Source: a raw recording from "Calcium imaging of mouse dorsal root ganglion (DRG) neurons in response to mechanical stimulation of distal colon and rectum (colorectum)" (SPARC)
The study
The authors keep ganglia connected to the mouse distal colon and rectum (colorectum) ex vivo, in warmed Krebs solution, and record sensory neurons while the colorectum is distended, sheared by fluid flow or exposed to chemicals, to characterize colorectal afferents and map where their cell bodies lie.

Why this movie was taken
It is one of many recordings collected across ganglia, animals and stimuli, not chosen for what it shows, and may be uneventful. L6 ganglion, mouse 20201008, saline group; the file name indicates graded colorectal distension (steps from 15 to 60 mmHg). VGLUT2 neurons express GCaMP6f (VGLUT2-Cre x Ai95D), brighter when calcium rises. Only a small share of a ganglion's neurons serve the colon. Left: widefield fluorescence, reduced in size. Right: same field, aligned, each spot's rise over baseline relative to its surroundings (black none, white 8%), lightly smoothed; it hides field-wide changes, and focus shifts, movement or debris can light it up. Rings or crescents there are probably dust. 175 frames, one in 7 of 1225, so brief events can be missed. No time stamps, stimulus times or scale; complete recordings in this series last about 30 to 35 s.

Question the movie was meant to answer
Do any neurons in this ganglion change their calcium signal during colorectal distension, and if so which, where and when?

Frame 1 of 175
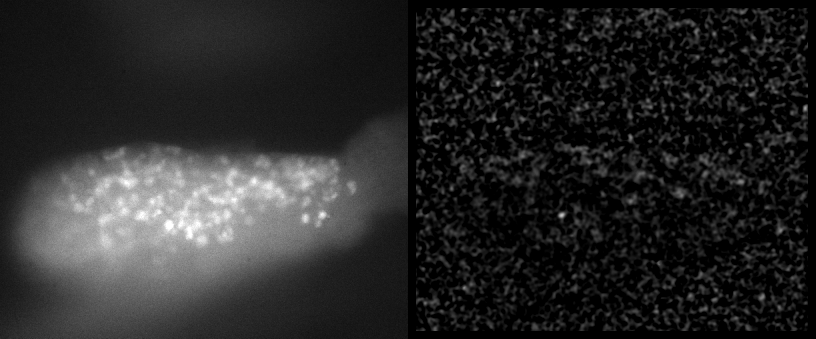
This L6 ganglion houses the cell bodies of sensory neurons, each a pseudounipolar cell with one branch running to the periphery and the other to the spinal cord. From other work, L6 afferents reach the mouse colorectum mainly through the pelvic nerve. Distension stretches their endings in the gut wall and opens mechanosensitive channels. If the resulting spikes invade the soma, voltage-gated calcium channels open and GCaMP6f brightens within a fraction of a second, then fades more slowly as calcium is cleared. Pressure steps should therefore pick out a few colonic neurons, with low-threshold cells joining early and high-threshold cells only at higher, potentially noxious pressures, while neurons serving skin, muscle or other organs stay quiet.

At this moment the ganglion looks close to rest. Dozens of VGLUT2-lineage somata are resolved along one side of it, and the haze over the rest probably comes from deeper, out-of-focus cells and axons. Some somata are much brighter than others, but that may reflect reporter level, depth or resting calcium, so it does not identify active cells. The change map shows mostly noise, with faint patches over the neuron band and one small brighter spot among the somata. That spot could be slight ongoing activity or a small shift, and a single frame cannot separate them.

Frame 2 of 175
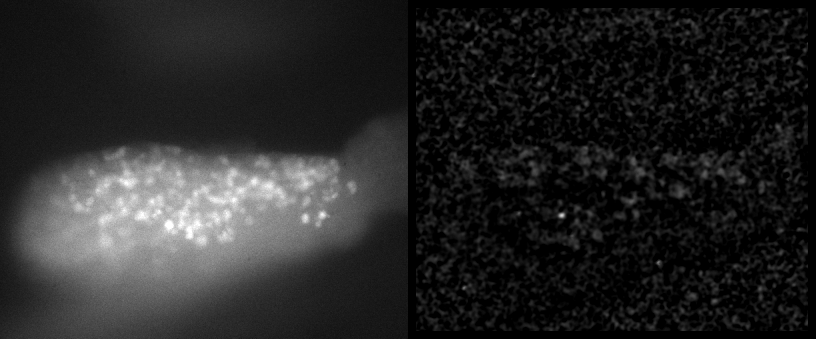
The ganglion stays near rest, with no neuron clearly starting a calcium transient over this interval, roughly 0.2 s if the recording is of the usual length. The resolved somata keep their relative brightness, and the patches over the neuron band remain faint and diffuse, without the compact, soma-sized rise expected when spikes invade a cell body.

The one small spot among the somata persists in the same place, which makes single-frame noise less likely. It could be a neuron with slightly raised calcium, perhaps from ongoing firing or a decaying earlier transient, since GCaMP6f signals can outlast this interval. A slight displacement of a bright cell or a fixed blemish would also persist, and the spot has no onset here to tie it to distension. Silence in the other cells fits a gut not yet distended enough to drive them, but also the small colonic share of this ganglion.

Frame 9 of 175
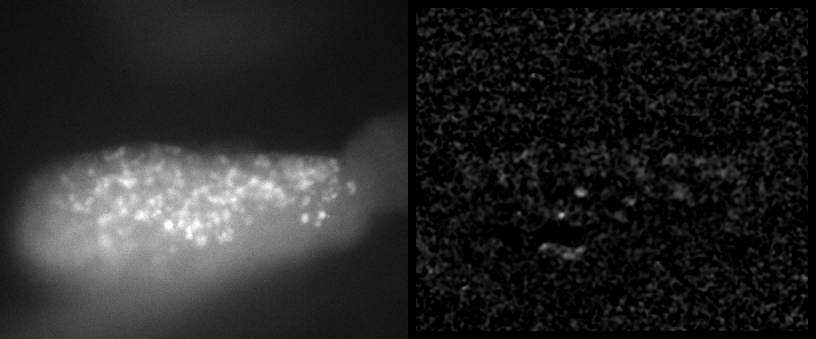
One neuron in the middle of the soma band now begins a calcium rise just as the ganglion is tugged. A compact, soma-sized patch is faint one sampled frame before this one and clearly stronger now, while most neighbours stay quiet. That onset, over a few tenths of a second, fits spikes invading a cell body and opening voltage-gated calcium channels. It makes this cell the first candidate responder.

The whole ganglion shifts by a fraction of a soma within the last two or three sampled frames, and a wavy, elongated patch with a dark zone on its soma side appears below the resolved somata. The patch is larger and more irregular than one soma, so this is tissue displacement and not a group of cells firing. Two other distension recordings from this series show a jump at this same time, while a shear recording does not, so the first pressure step has probably just begun and pulled on the ganglion through its nerve. The neuron's near-simultaneous onset fits a low-threshold distension response, although the same shift could contribute to so small a rise.

The older, smaller spot has held nearly steady for over a second, so a decaying transient now looks less likely than a fixed or slightly displaced feature.

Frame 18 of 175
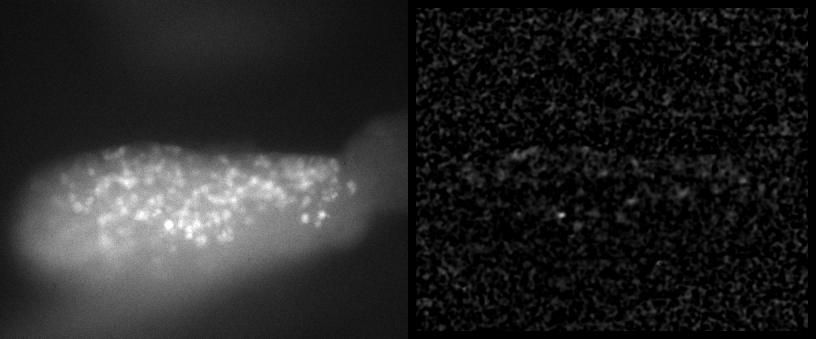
The candidate neuron in the middle of the soma band is now clearing its calcium. Its compact signal is still strong about 0.4 s after the previous note, then fades stepwise and is close to background by now, roughly 1.7 s on. This quick rise and slower, soma-confined decay fits a brief burst of spikes followed by pumping and buffering of the calcium that entered, with GCaMP6f unbinding. If the first pressure step is still on, the neuron signalled its onset and then fell silent, as a rapidly adapting ending would; a chance burst at that moment remains possible.

The wavy patch below the somata had vanished within about 0.4 s, while the neuron's signal outlasted it by more than half a second. That points to a brief jolt of the tissue, and weakens motion as the explanation for the neuron.

A very faint soma-sized patch beside the steady small spot appears partway through. It coincides with a bright resting soma whose own brightness barely changes, so a trace of displacement explains it better than a second firing neuron. No wider recruitment is visible.

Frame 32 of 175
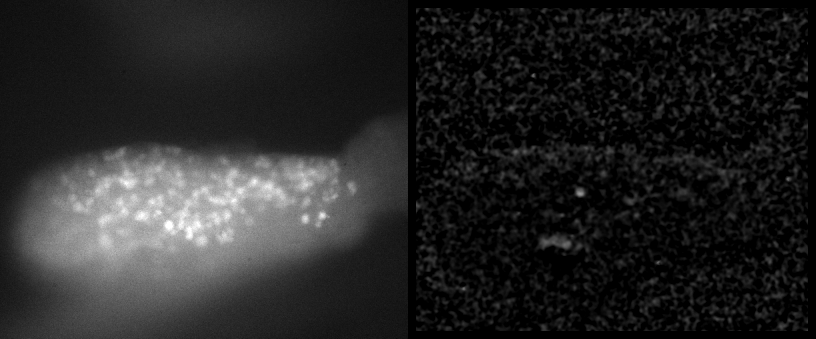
A neuron in the middle of the soma band fires again, apparently the candidate from earlier. Its soma is nearly dark at the previous note, bright about 0.4 s later, dims slightly, then climbs to a higher peak near 1.8 s and is fading now. A second rise before the first has cleared suggests two closely spaced bursts, with new calcium entry adding to what remained. Both bursts fall while the ganglion lies still, probably during the first pressure step, so they would fit an afferent driven intermittently by a distended gut; ongoing firing would look the same.

The wavy patch below the somata returns only now, this time with its dark zone on the side away from the somata, and a faint line appears along the ganglion's edge. The opposite polarity suggests that the tissue springs back as the first step ends, about 4.5 s after it began. The neuron brightened well before it, so this movement does not explain the transient.

The small spot I judged probably fixed has faded almost to background, so a fixed blemish is now unlikely; slow calcium decay or a reversing displacement remain possible. No other neuron is clearly recruited.

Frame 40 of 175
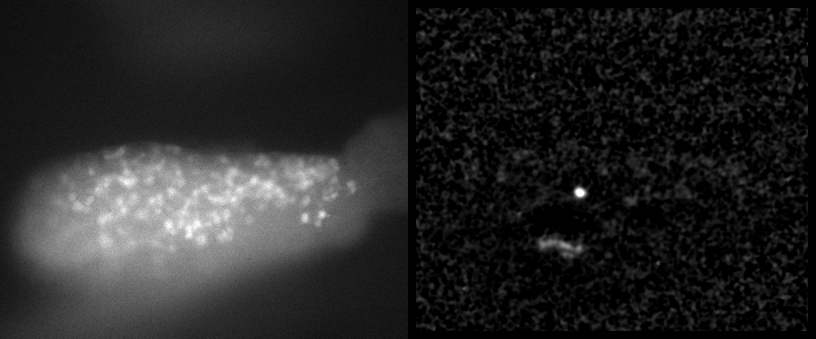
The candidate neuron in the middle of the soma band fires again before it has fully cleared its previous calcium load. Its signal sinks to a remnant about 0.5 s after the last note, then climbs over roughly a second to a strong, compact peak. The rise starts as fast as earlier ones but goes on for longer, so calcium is probably summing over a longer train of spikes that outpaces extrusion. This third episode strengthens the case for repetitive discharge.

The tissue is pulled again late in this rise: the wavy patch disappears, then returns with its dark zone back on the soma side as at its first appearance, and one bright lower cell abruptly loses prominence. The matching polarity suggests that the second pressure step begins now, about 1.5 s after the first ended. The neuron began to brighten some 0.7 s before this pull, so neither motion nor the new step explains its onset. Firing that starts between steps is awkward for a purely distension-driven cell, and would fit ongoing discharge or an after-effect of the first step. A faint patch beside the neuron stays weak, and no second neuron is convincingly recruited.

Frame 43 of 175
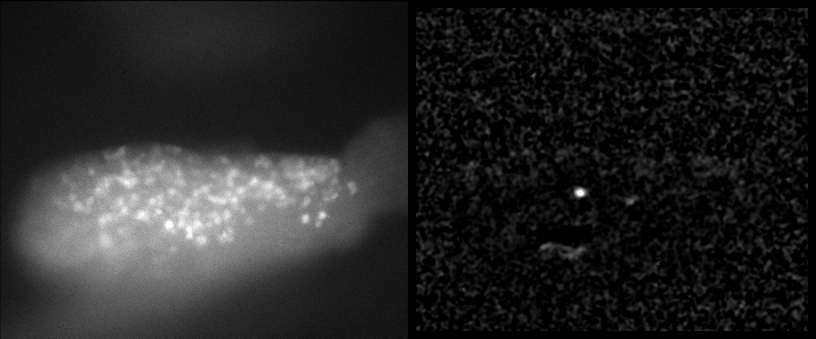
The candidate neuron reaches its peak and begins to clear its calcium load. Its soma looks almost flat because the map is at its ceiling there, but averaged over the cell the signal peaks just after the previous note and has fallen by roughly 15% now. Calcium entry therefore probably slowed soon after the peak, and continued firing is not needed to explain the apparent plateau.

Motion is an unlikely source of this signal, because the tissue partly settles while the neuron stays bright. The bright lower cell regains its sharpness within one sampled step, and the wavy patch and its dark zone shrink. That cell shows no matching rise in the change map, so its return probably reflects refocusing rather than firing.

The faint patch beside the candidate is slightly clearer in the last two sampled frames. It could be a weakly active second neuron, but it emerges as the tissue settles and remains close to noise, so recruitment is unproven.

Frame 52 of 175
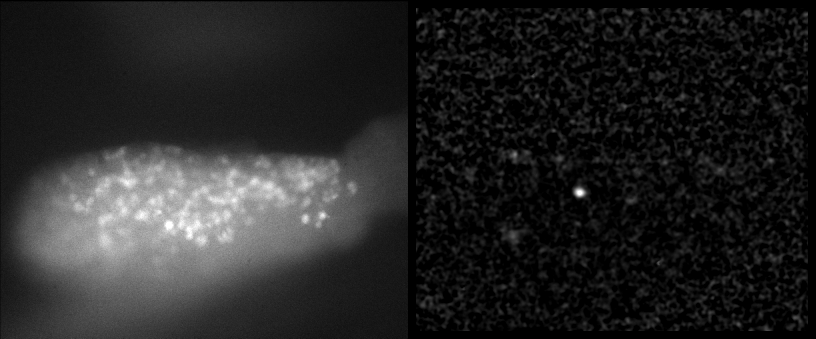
The candidate neuron clears much of its calcium and then fires again. Its soma fades to about two-fifths of its peak over about 1.1 s, brightens sharply within the next 0.4 s, and is brighter still now. The onset is about as steep as the previous climb, so a similar burst of spikes is probably reloading a cell that had not fully recovered. The wavy patch and its dark zone fade out before this rise, making it the cleanest evidence so far that the signal is neuronal rather than movement. Bursts one to two and a half seconds apart show intermittent discharge. If the second pressure step is still on, this burst comes well into it and not at its onset.

A broader, dim patch appears at the lower edge of the soma band early in the interval and persists for over a second. It could be a deeper, blurred neuron with a small calcium rise, but it emerged as the tissue took up its new position, so displacement or refocusing is the likelier explanation. The faint patch beside the candidate is little changed and close to background, so a second active neuron there remains unproven.

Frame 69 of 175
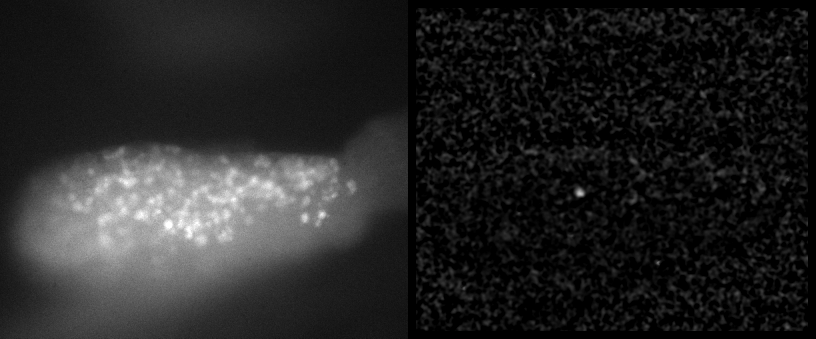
The candidate neuron fires in repeated bursts that keep its calcium high for longer than before, then clears. After a slight dip its soma brightens again near 1 s and once more near 1.9 s, then dims through the last second or so to a moderate remnant. The ripples suggest bursts roughly a second apart, each arriving before the last load is gone, and the map's ceiling hides how tall they are.

The ganglion makes a small shift about 2.5 s into the interval, probably the release of the second pressure step. The soma is already dimming by then and goes on dimming, so its firing slackened just before the release and no new burst follows it. That would suit an afferent driven by the distended gut. The wavy patch is nearly absent, so motion is an unlikely cause of the plateau.

A soma near the end of the ganglion away from the adjoining tissue brightens weakly twice, near 1 s and near 1.9 s, each time for a few tenths of a second. These small rises, close to noise, could each be one or a few spikes in a second neuron.

The dim patch at the lower edge of the soma band wavers for about two seconds, then sinks into background after the shift. A displaced or defocused feature explains that timing better than a weakly active deep neuron.

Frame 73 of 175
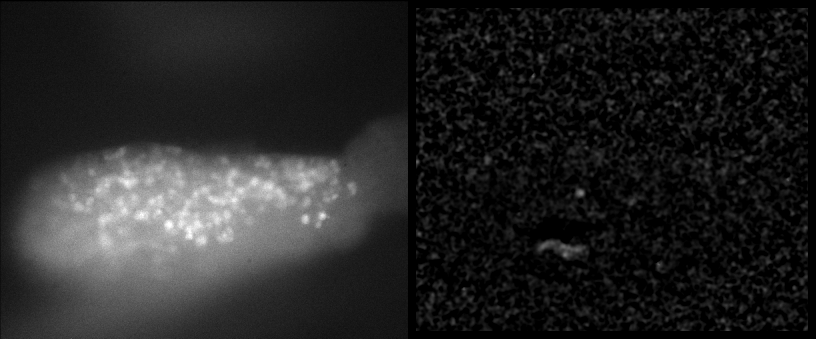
The candidate neuron keeps clearing calcium from its long discharge, with no sign of a new burst. Over about 0.7 s its soma dims gradually from moderate to weak but stays compact and in place, as expected if spiking has slowed or stopped while pumps and buffers remove the load. Sparse residual spikes could be slowing the fall, but would be hard to resolve here.

The tissue is pulled again late in this decline. The wavy patch is absent at first, appears faintly one sampled step ago and is now clear, with a dark zone on its soma side, while the bright lower cell softens slightly. This is the third pull with that polarity, about 6 s after the second, as the second came about 6 s after the first. The regularity fits a third pressure step more than random gut contractions or handling. The candidate simply goes on fading, further separating its signal from the movement.

A faint rise, barely above background, appears at the soma near the free end of the ganglion that brightened weakly before; it is too slight to call firing yet.

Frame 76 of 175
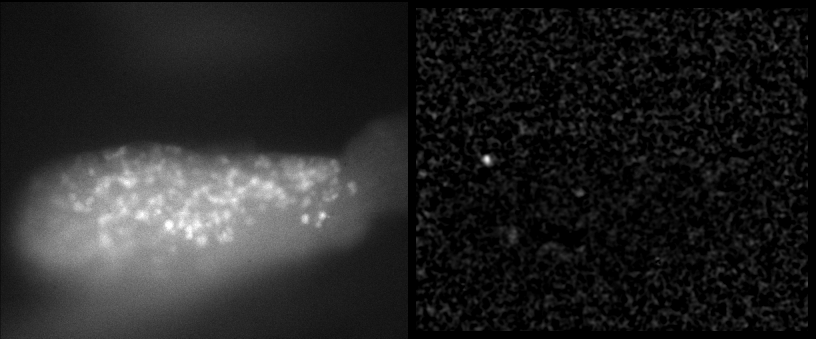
A second neuron now fires clearly: a compact soma near the edge of the band, at the end of the ganglion away from the adjoining tissue, loads with calcium over about 0.6 s. It was barely above background at the previous note, is clear one sampled step later, and climbs to a strong peak by now, about twice the height of its earlier weak rises. This stepwise rise fits a short spike train adding calcium faster than the cell can clear it.

Its onset coincides with the pull on the ganglion that probably marks the third pressure step, so a response to the onset of a stronger distension is a reasonable reading, though one coincidence does not prove it. The first candidate keeps fading to a weak remnant, so the two cells are not firing in step. They could have different thresholds or adaptation, serve different tissues, or simply fire independently.

The wavy patch weakens as the tissue settles, yet the new soma keeps brightening, so motion is a poor explanation. A dim, diffuse patch beside the wavy one emerges late, in the same place as after the previous pull, and probably only reflects the ganglion's new position.

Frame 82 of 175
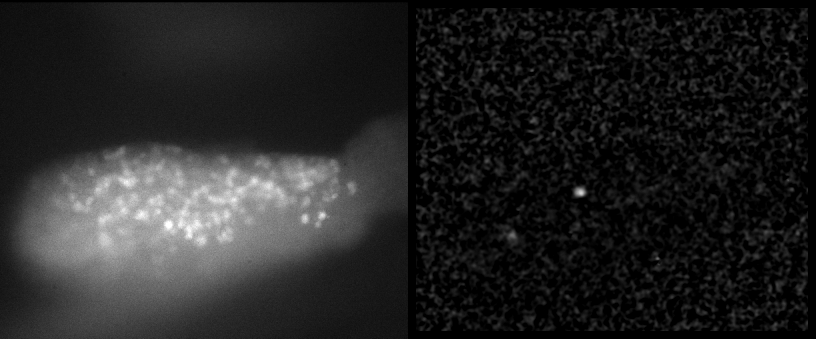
The two responding neurons swap states: the newly active cell near the end of the ganglion clears its calcium while the mid-band candidate fires again. The second neuron's soma dims steadily from its peak over about 1 s and is almost lost in background now. This rise and uninterrupted fall fits one short burst with little spiking afterwards. The candidate stays a weak remnant for about 0.6 s, then brightens sharply within one sampled step, climbs a little more and holds, as expected when a fresh burst reloads a soma that has not fully cleared.

The wavy patch is gone within the first step, well before the candidate's onset, so movement is unlikely to explain this new rise. If the third pressure step is on, the second neuron answered its onset and the candidate fired only about a second later, so distension would be driving them differently. Their opposite courses argue against a shared focus change, but do not prove that either cell serves the colorectum.

The dim, diffuse patch low in the soma band outlasts the brief jolt by about 1 s. It would do so if the ganglion is being held in a new position, so a lasting displacement now looks likelier than a blurred deeper neuron.

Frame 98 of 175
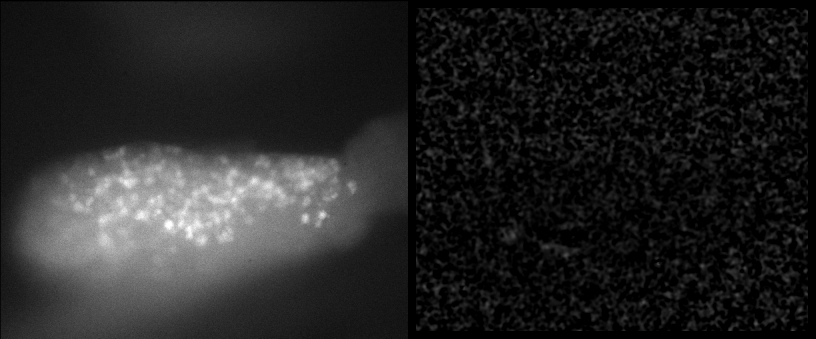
The mid-band candidate clears its calcium and falls quiet. Its soma dims with one brief hesitation, is down to a faint remnant by about 1.5 s, and sinks close to background by now, with no clear reload. This fall over nearly 3 s fits a burst that ended soon after the last note, with pumps and buffers returning calcium to rest. Since the second episode, new bursts had arrived before the soma fully cleared, so its drive has probably paused or its firing has become sparser. If the third pressure step lasted through most of this interval, the cell adapted or fell silent while the gut was still distended.

A soma-sized rise appears near the end of the ganglion in the second neuron about 0.8 s ago, reaches roughly half of that cell's earlier peak, and has partly faded. A few spikes could explain it. The wavy patch returns only afterwards, as the ganglion shifts back, probably at the release of the third step, so movement does not readily explain this rise.

The dim, diffuse patch low in the band persists until this shift and then weakens, more like a position change held through the step than a discrete burst.

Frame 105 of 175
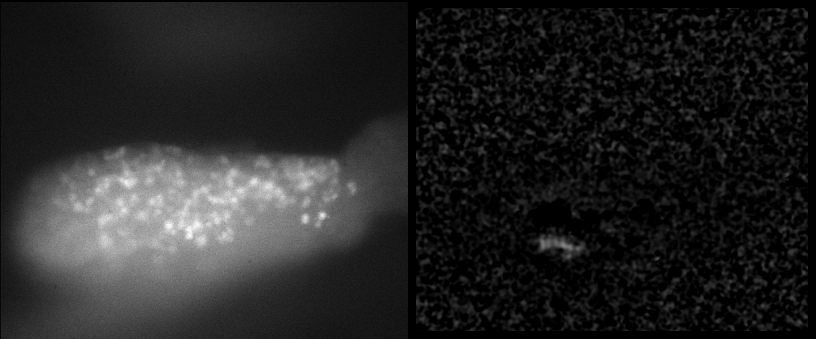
Both responding neurons stay quiet through what is probably the gap between two pressure steps. For about 1.2 s the change map shows no compact rise at the mid-band candidate, and the second neuron's small signal clears, so the candidate's pause now approaches 3 s. Its drive has probably lapsed or become too sparse to load the soma visibly, though a brief event between sampled frames could be missed.

The wavy patch disappears within one sampled step, returns faintly about 0.2 s ago and is strong now, with a dark zone on its soma side, as the bright lower cell softens sharply. The polarity and the interval of about 6 s since the last such pull suggest that the fourth step is starting. The dimming looks like displacement or defocus, not inhibition of that cell. Neither neuron has lit up with the movement so far, so the movement alone does not generate their earlier signals.

The dim, diffuse patch low in the band sinks into noise within about 0.6 s, before this movement begins. It came with the previous pull and left with the release, which makes displacement the best explanation and a blurred neuron unlikely.

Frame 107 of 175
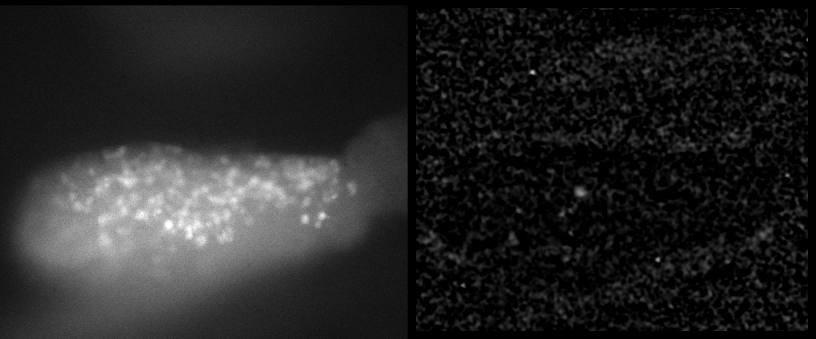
The mid-band candidate ends its pause of roughly 3 s and loads with calcium again, just after the ganglion is pulled. Its soma is indistinguishable from background at the previous note, faint one sampled step later and clearly brighter now, a compact rise over about 0.4 s that fits a new burst of spikes. Its earlier silence therefore looks like a gap in intermittent firing, not a lasting shutdown.

This pull deforms the ganglion more than any earlier one, as expected if it is the fourth and strongest pressure step. The neuron's onset within a few tenths of a second repeats what it did at the first pull, which favours drive from the distended gut; at the other two pulls it fired earlier or about a second later, so the coupling is loose. The wavy patch weakens and then disappears, the bright lower cell sharpens within one step, and faint bands appear along the ganglion's edges as it settles in its new shape. The soma keeps brightening as the wavy patch vanishes, and similar rises occurred without movement, so firing remains the better explanation.

The second neuron shows no clear rise. The pinpoint spots, including one outside the ganglion, are smaller than somata and probably dust displaced by alignment.

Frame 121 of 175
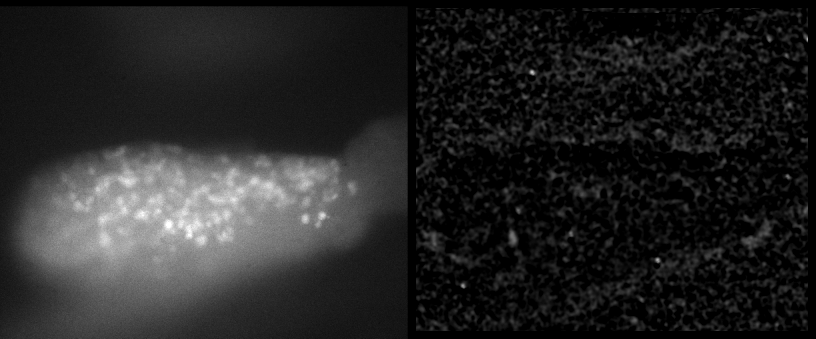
The mid-band candidate completes another firing episode and clears most of it. Its soma holds a moderate calcium load for about 0.4 s, climbs to a compact peak near 1 s, then dims to less than a third of that peak now, some 1.7 s later. The pause before the climb suggests a second cluster of spikes arriving on top of the first. The fall, quick at first and then slower, fits firing that stopped soon after the peak, leaving pumps and buffers to remove the load. The wavy movement patch stays away throughout, so the rise I called loosely coupled to the pull looks convincingly neuronal.

The ganglion stays in its new shape: the bands along its margin and a small, elongated patch low in the band, where the dim patch sat after earlier pulls, all persist. The fourth pressure step is therefore probably still on while the candidate goes quiet, so the cell adapts quickly or responds mainly to the change in pressure, if pressure drives it at all. The second neuron shows no clear burst, although this is probably the strongest step, so it does not follow pressure in a simple way. Recruitment has not visibly spread.

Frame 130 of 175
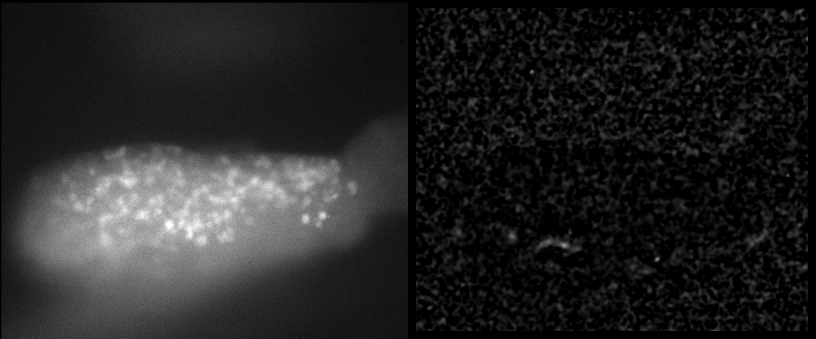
The mid-band candidate returns to rest without firing again. Its remnant sinks gradually into background over about 1.5 s and no new compact rise interrupts it, as expected once spiking has stopped and pumps are removing the last of the load. A single brief burst could still have been missed. The second neuron also shows no clear transient, so neither known responder is visibly active by now.

The ganglion moves abruptly at the end: it springs back from the shape it has held for about 4.5 s, and the wavy patch, absent one sampled step ago, is distinct now. The bands along the ganglion's margin and the dust-like point outside it weaken in the same step, as expected from a return to the earlier position. This is probably the release of the fourth pressure step. The candidate had fallen silent well before it, so it did not signal the whole of the stimulus.

The small elongated patch low in the band had already faded somewhat and is now a dim spot, which again fits displacement better than a weakly active cell. Again, movement has not lit up either responder, though any delayed response would come later.

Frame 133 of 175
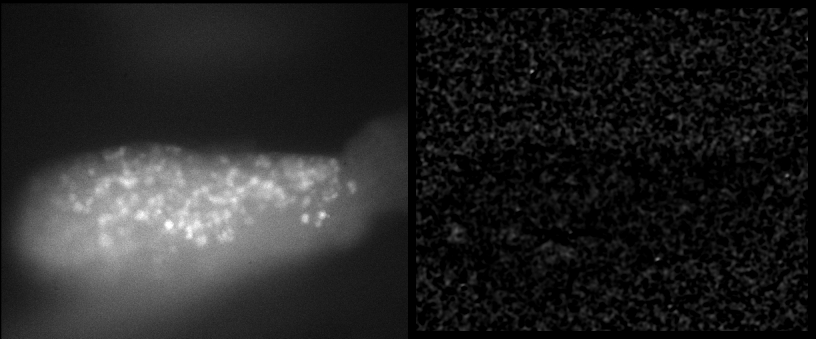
Both responding neurons stay at rest while the ganglion settles from its latest movement. Over about 0.6 s, neither the mid-band candidate nor the second neuron shows a compact rise. Earlier pauses ended in new bursts, so this silence does not show that the candidate's drive has ended. If the movement was the release of the fourth pressure step, neither cell fires at stimulus offset, at least so far.

The wavy patch is still strong one sampled step after the previous note, then collapses as the bright lower cell regains prominence. The dim spot low in the band fades alongside it. That spot has accompanied each held displacement and gone with each release since the second pull, so displacement or refocusing is far likelier than a weak calcium rise there. A different dim, diffuse patch now lies in the hazy end of the ganglion, where it could be a deeper feature coming into focus.

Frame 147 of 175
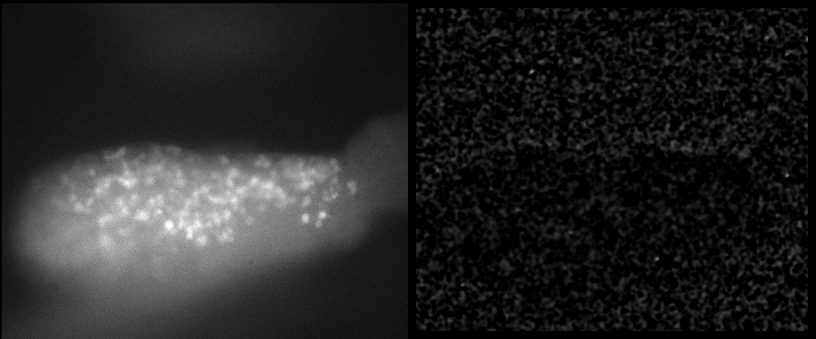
Both known responders remain at rest, and the mid-band candidate's pause now reaches about 4.5 s, the longest since its bursts began. Neither it nor the second neuron forms a compact rise over roughly 2.6 s, so the candidate's spiking has probably stopped or become too sparse to load the soma visibly. The ganglion has returned close to its first position and no further pull follows, although a fifth at the earlier rhythm of about 6 s would have come by now. The four pressure steps are probably over, and the loss of peripheral drive would explain the quiet; adaptation or a lull in spontaneous firing would also fit. A brief event between sampled frames could be missed.

The wavy patch does not return, so this silence is not obscured by motion. The dim, diffuse patch in the hazy end of the ganglion away from the adjoining tissue lingers and sinks unevenly into noise. A deep neuron slowly clearing calcium is possible, but refocusing after the release is at least as likely. No new neuron is recruited.

